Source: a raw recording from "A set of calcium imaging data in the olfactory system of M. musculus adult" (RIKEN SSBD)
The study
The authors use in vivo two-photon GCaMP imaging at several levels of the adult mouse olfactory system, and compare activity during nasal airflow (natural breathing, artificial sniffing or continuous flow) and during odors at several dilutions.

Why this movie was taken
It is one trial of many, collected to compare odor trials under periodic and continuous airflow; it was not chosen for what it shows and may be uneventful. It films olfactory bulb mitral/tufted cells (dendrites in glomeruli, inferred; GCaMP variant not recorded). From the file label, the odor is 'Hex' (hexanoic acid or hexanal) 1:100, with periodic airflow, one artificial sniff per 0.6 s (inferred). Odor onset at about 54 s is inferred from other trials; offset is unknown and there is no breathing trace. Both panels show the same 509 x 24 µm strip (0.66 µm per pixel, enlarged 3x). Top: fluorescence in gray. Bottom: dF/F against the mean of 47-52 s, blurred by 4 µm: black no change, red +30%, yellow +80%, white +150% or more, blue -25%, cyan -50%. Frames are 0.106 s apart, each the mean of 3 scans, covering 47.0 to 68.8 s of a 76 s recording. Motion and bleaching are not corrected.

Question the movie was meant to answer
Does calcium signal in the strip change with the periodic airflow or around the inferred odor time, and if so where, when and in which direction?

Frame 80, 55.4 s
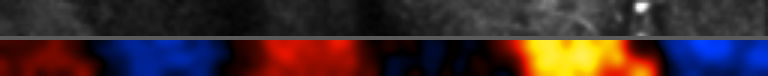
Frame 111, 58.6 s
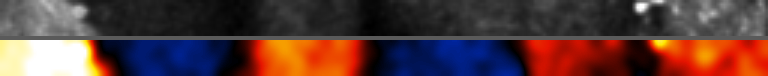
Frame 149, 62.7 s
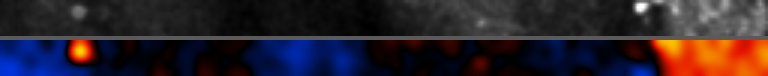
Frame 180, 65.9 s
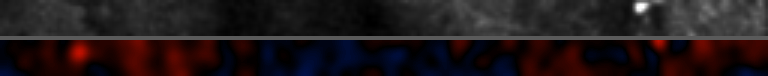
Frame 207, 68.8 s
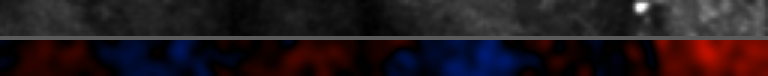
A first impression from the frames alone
Off-response: a deep trough, then seconds of raised cycling in a unit that was rising during odor. Seen: the end glomerulus falls below its mean by 60.7 s and is strongly low at 61.3 s. It is raised at 61.9 s and about 44% up at 62.7 s, then declines slowly while keeping airflow cycles. Notes report the same sequence in the second periodic trial and a shallower trough under continuous airflow. Established: odor offset responses occur in bulb neurons. Inference: inhibition followed by rebound, release of presynaptic inhibition, or a slowly clearing low odor concentration that this unit prefers could explain it. The last possibility is attractive because the unit was weakly excited by the first pulse. The deep trough argues that more than slow clearance is at work.

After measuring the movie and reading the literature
Excited glomerulus dips, then glows after the smell
In one patch of one mouse's olfactory bulb that pulses with nasal airflow, the signal after an odor dropped for about one sniff in both of two pulsed-air trials, then stayed about 50% above normal and faded over several seconds in all three trials examined; the cause was not tested.

The deciding tests could not be run: nothing here measures odor at the nose, sensory input or inhibition. The response is real; its cause is untested. It rests on one glomerulus in three trials of one strip, apparently one mouse.

The end glomerulus pulses with nasal airflow before odor and more strongly during it. In the main trial all 12 expected airflow peaks before odor and all 10 during it are present. The next is missing, with fluorescence at most -34%, and the following one returns to +37%. The second periodic trial gives the same count: 12, 10, one missing, then recovery. The minimum is -41% and -36%, below the normal between-sniff floor. With continuous airflow there is only a one- or two-frame dip to -16%, so the deep trough appears in two of three trials.

The raised phase appears in three of three: +46%, +47% and +56%, with rough time constants of 4 to 6 s. It is first mainly tonic: cycle amplitude falls to about half or two-thirds of its baseline value before recovering. Reduced cycling is not special to this unit, since two glomeruli that odor excites also lose cycling afterwards. What sets it apart in this strip is the raised mean.

Motion, saturation and repeated frames do not explain this. Averaging three scans per frame could blunt a peak but could not delete one cycle or hold the signal up for seconds. A missed air pulse is unlikely because an odor-suppressed glomerulus keeps its rhythm through the gap.

The best reading, by inference, is an odor-offset response (about 0.5): inhibition or adaptation outlasts odor, then a slow excitation is uncovered. One result limits this. The continuous trial has the raised phase without a deep trough, so rebound from a trough is not required. Residual low-dose odor, acting on a unit partly suppressed at high dose, is a strong rival (about 0.35). It fits the smooth decay and the smaller first odor peak in all three trials, and non-monotonic glomeruli are known. The fast fall of other glomeruli weighs against it but does not exclude a more sensitive receptor. Sensory input could also be the origin, since mitral/tufted suppression usually accompanies reduced glutamate.

The nearest paper opened reports inverted, long-lasting after-responses in mouse mitral/tufted glomeruli, which three neighbours here resemble. What remains is one glomerulus excited both during and after odor with one missing airflow response between: a new case of a known kind. The likely source paper was not available, so it may already show these traces. Nostril odor measurement with axon-terminal imaging would decide.

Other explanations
1. Slowly clearing low-dose odor acting on a unit partly suppressed at high dose, about 0.35.
For: smooth 4-6 s decay in 3 of 3 trials; raised phase present in continuous air without a deep trough; first odor peak (+49%, +50%) smaller than later ones in both periodic trials and in the continuous trial (+36% then +107%); non-monotonic mitral/tufted glomeruli are known; unit E has a late bump after A's last peak, possibly a weakly odorized breath.
Against: A and C drop below baseline within about one to two sniffs, but they may be less sensitive. Clearance alone does not give a trough below the pre-odor floor.

2. Sensory-neuron origin (receptor inhibition, depolarization block or adaptation, then recovery), about 0.15; overlaps with 1. For: suppressive mitral/tufted calcium responses nearly always accompany reduced glutamate. Untested here.

3. Missed air pulse at valve switching, about 0.03 as sole cause. Against: B keeps rhythm, and it would not raise the signal. A shows almost no cycle just after offset and C a small one, which alone would have been compatible with it.

4. Motion, focus, bleaching, scattered light or display, under 0.02. Against: uniform in sub-regions, repeated, opposite changes in other units. The rest of the strip (columns 0-639) dims only 4% (main) and 7% (trial 20) at 61.0-61.5 s.

Readings are not mutually exclusive.

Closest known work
- PMC13066794 (opened, passages read): nearest. Mouse mitral/tufted glomeruli have long-lasting OFF responses anticorrelated with ON responses; release of inhibition is proposed. Same: persistent post-odor activity in GCaMP-imaged glomeruli; A and C (up, then down) and B (down, then up) fit its inversion. Left as new: one glomerulus up during and after odor, with one missing airflow response between, under controlled airflow. I did not check whether individual glomeruli in its figures show this.
- PMC3578271 (opened, passages). OFF responses and rebound after inhibition in juxtaglomerular neurons. Different: single neurons, not an excited mitral/tufted glomerulus.
- PMC8059884 (opened, passages). Glutamate onto mitral/tufted dendrites can outlast odor, or facilitate (hexanoic acid is an example). Different: no trough then raised phase in passages read.
- PMC6397952 (opened, passages). Some mitral/tufted cells respond to concentration decrements.
- PMC11908152 (opened, passages). Non-monotonic dose responses; supports rival 1.
- PMC13116878, PMC6597857 (opened, word searches only). No matching sequence in the passages returned.

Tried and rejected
- Indicator decay alone: rejected; fluorescence undershoots its pre-odor floor, then rises.
- Motion, saturation, repeated frames: rejected.
- Frame averaging or excerpting: each frame averages 3 scans (0.106 s) and a sniff lasts 0.6 s, so averaging can blunt peaks but cannot remove one cycle or create seconds of raised signal. The dF/F scaling was avoided by measuring the top panel. Offset clipping could change percentages, not direction. The excerpt hides full recovery.
- 'Raised cycling' as amplified cycling: rejected for the first one to four seconds.
- Rebound from the deep trough as the necessary cause of the raised phase: not supported, because trial 17 has the rise without a deep trough.
- A special phase shift in END: rejected; its roughly -0.1 cycle shift after odor is similar in B and C.
- Global suppression as sole cause: rejected; B rises and A and C stay low while END is high.
- Dip at columns 650-662: similar to END, probably its edge (inference); not counted as a second unit.

